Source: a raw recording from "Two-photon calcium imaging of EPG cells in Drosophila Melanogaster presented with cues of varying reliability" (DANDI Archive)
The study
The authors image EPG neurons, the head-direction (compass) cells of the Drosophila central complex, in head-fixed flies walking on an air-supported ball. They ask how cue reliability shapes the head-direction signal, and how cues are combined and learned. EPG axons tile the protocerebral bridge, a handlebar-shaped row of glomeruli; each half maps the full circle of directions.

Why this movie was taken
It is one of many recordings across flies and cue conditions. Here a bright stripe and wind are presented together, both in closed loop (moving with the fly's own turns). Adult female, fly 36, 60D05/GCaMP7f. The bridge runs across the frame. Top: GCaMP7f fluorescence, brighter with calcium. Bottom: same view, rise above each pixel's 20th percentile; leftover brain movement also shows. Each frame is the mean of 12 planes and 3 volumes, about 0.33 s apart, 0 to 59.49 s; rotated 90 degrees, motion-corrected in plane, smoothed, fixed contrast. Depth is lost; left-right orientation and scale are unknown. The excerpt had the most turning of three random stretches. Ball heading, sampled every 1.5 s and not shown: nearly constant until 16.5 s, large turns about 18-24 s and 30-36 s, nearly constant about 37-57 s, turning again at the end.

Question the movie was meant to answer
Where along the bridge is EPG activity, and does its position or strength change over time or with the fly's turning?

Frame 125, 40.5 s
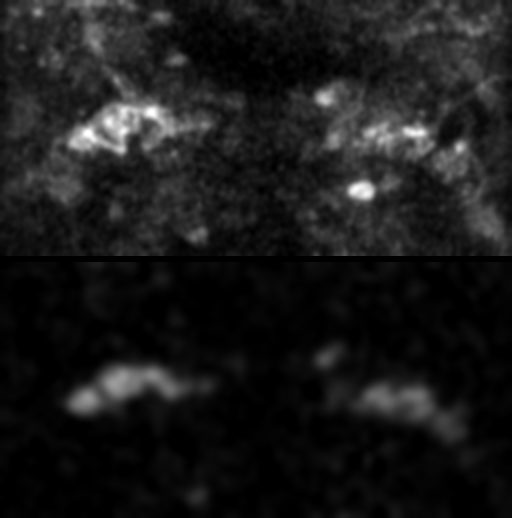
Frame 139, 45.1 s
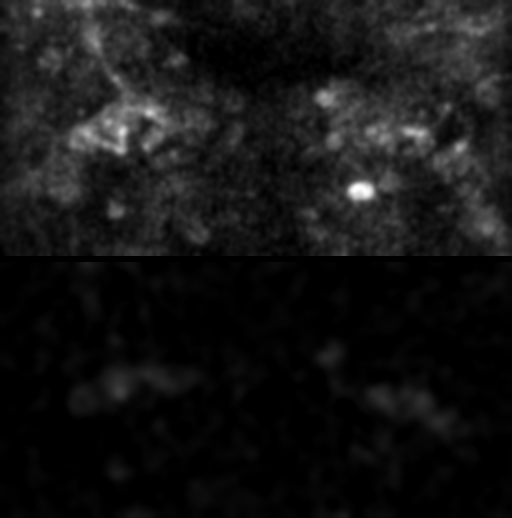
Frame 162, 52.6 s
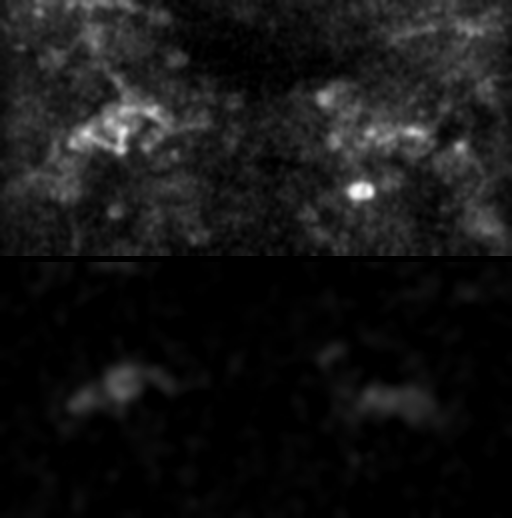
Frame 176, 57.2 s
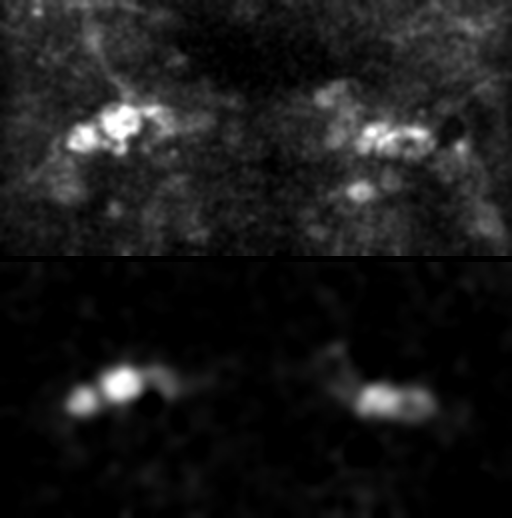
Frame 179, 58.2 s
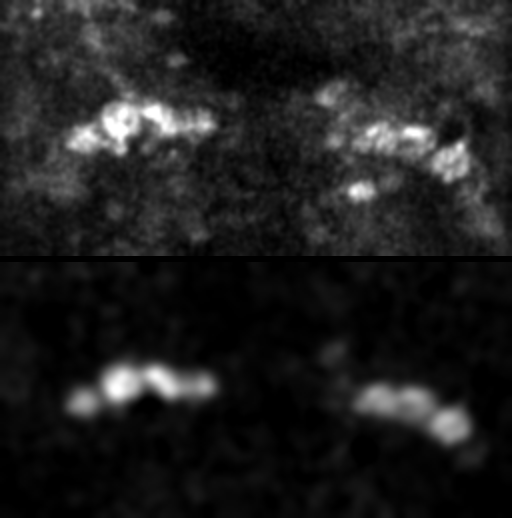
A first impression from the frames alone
The compass carries a second, widely separated heading for about 2.5 s while the fly does not turn. Frames show that, as the faded bump returns, activity already stretches past its usual inner edge at 45.8 s. From 46.7 to about 48.7 s a second weak peak stands beside the original in both halves, matching or outshining it at 47.1-47.4 s. It lies more than 90 degrees away, in the glomeruli used near 33 s, and ball heading is constant at every 1.5 s sample. Established knowledge: a ring attractor should normally hold one bump, because broad inhibition suppresses rivals. Inference: at low amplitude, inhibition may be too weak to enforce a single bump. The second site could then reflect a recently used heading (trace or learned cue mapping), a conflict between stripe- and wind-driven positions, or replay-like drift. Matched sites in both halves make noise or brain movement unlikely. The early widening suggests a split growing from a broad bump rather than an instant jump.

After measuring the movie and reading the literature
Fly compass briefly shows two headings at once
In one recording of a fly that was barely turning, the brain compass dimmed and then for about two seconds showed activity at two places about 105 degrees apart in both halves of the bridge, with weaker or less secure look-alikes in two of five other recordings.

What cannot be settled comes first. Full-rate ball heading, cue traces, single planes and single volumes were not available, so the cause is untested, and a bump switching faster than the frames cannot be separated from two held together.

The compass neurons normally show one bump in each half of the bridge. In one event, in fly 36, the bump settled after a turn, faded, and at about 47 s a second bump appeared in both halves. Contrast-raised frames show it from frame 144 to 150, and a kymograph shows a discrete patch where the bump sat near 33 s. Against the way those glomeruli follow the main bump during the still period, sites 5, 6 and 14 rise about 4-10 SD, and site 13 less than 3. The sites between do not rise, so this is a second compact bump, 100-110 degrees away. Shift, a reference body and background are flat. The ball reads -203, -204, -204 degrees.

Averaging matters. Each frame pools three volumes and twelve planes, and calcium lingers. The two bumps rise and fall in step (r = .87, p = .02, six frames), favouring coexistence, but a shared gain could do the same. Two of those six frames are nearly second-bump only and do not favour a two-bump fit. Plane averaging is unlikely to create a matched peak in both halves without movement. The excerpt was one of three random stretches, chosen for turning, so frequency is unknown.

Two of five other movies hold look-alikes. In fly 36 with wind alone, the same sites light at 20.3-22.9 s, for two frames without the original bump, which speaks for switching. Fly 39 with stripe alone shows two bumps 135-150 degrees apart at about 9.5-11.8 s, but a non-bridge body vanishes in those frames, so movement is possible. There the two positions had been used at headings only about 15-40 degrees apart, so they are two bump positions, not clearly two headings.

A dip in activity came first in the main event, yet the bump is dim at other times without a second one, so low activity alone is not enough. Weakened inhibition, memory and stored cue mapping remain inference.

The source paper fits one bump per time point and drops immobile moments from its accuracy measures; I found no mention of double bumps, but could not see figures. The nearest paper opened, on standing flies in darkness, tracks one angle and finds little drift. What is left as new is one well-measured double bump at steady heading. Competition between bumps is a familiar idea, so I call it a new case of a known kind.

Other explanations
1. One bump hopping faster than the frame rate. For: pure B frames in rec_15981965; near B-only frames 146 and 150; calcium decay (old site falls 1.36 to .53 in about .65 s). Against: A and B co-vary positively; A rises again at 47.7-48.05 s while B is high. 35%.
2. A real brief turn and return between samples. For: ball sampled only every 1.5 s; B matches the position held near the -279 deg sample. Against: the 48.0 s sample is -204 while B is strong; the ball would have to return to within 1 deg twice; no extra signal in sites 4 and 12. 10%.
3. Broadening of one bump. For: shoulder at 45.8 s. Against: compact residual, unchanged gap sites; fits favour two bumps in frames 144, 145, 147-149. 5%.
4. Movement or depth change. Main event: against, shifts, body and background stable, both halves match. 2% there. For fly 39 it remains open.
5. Unrecorded cue event. For: cue traces unavailable. Against: 800 s both-cues closed-loop block, no shifts described. 3%.
6. Stripe-wind conflict as sole cause. For: both cues on, possibly with different starting offsets. Against: look-alikes with one cue alone, though those are weaker evidence and stored mappings could persist.

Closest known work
Nearest opened: PMC11537979. Same: EPG bump in standing flies. Differs: darkness, one population-vector angle per time point, drift distribution peaked at zero; two simultaneous peaks would not be separated. Left as new: two resolved peaks per bridge half in a fly with steady heading and cues on. PMC12321575 (opened): same data; single-bump fit. PMC5440168 (opened by term search): its 'two bumps' are one per half, the normal anatomy. PMC12724720 (opened by term search): cue plasticity; no two-bump passage found. PMC13450861 (opened by term search): no match. PMC9584540 (listing only): theory of multi-bump attractors. PMC10060160 (listing only): mouse head-direction population during drift and reorientation. From memory, unchecked: EPG bumps jumping between two offsets in symmetric scenes, and competing bumps under optogenetic drive. A last search for these was refused, so the literature check is incomplete.

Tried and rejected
A peak-prominence test (over .15 in both halves) flagged only the fast turn at 32.7-33.0 s and none of the event, because its trough is shallow. The B baseline over 36-57 s gave weak z (3.2 left, 1.3 right) because it included post-turn decay and the 57 s onset; the A-conditioned null replaced it. The fit detector flags 15 of 70 still frames in the main movie: 9 in frames 144-155, including two weak ones after the event (154, 155), and 6 elsewhere at 75-90 deg, discarded as broad bumps. It finds 70% of synthetic double bumps in the main movie, 37% in rec_15981965 and 7% in rec_15981990. Other still hits at 105 deg or more, such as 33.0 and 34.3 s in rec_15981965 and 14.4 s in rec_15981981, are weak and were not followed up. Hits during turning are expected from averaging and decay. Motion was not measured in the other movies.

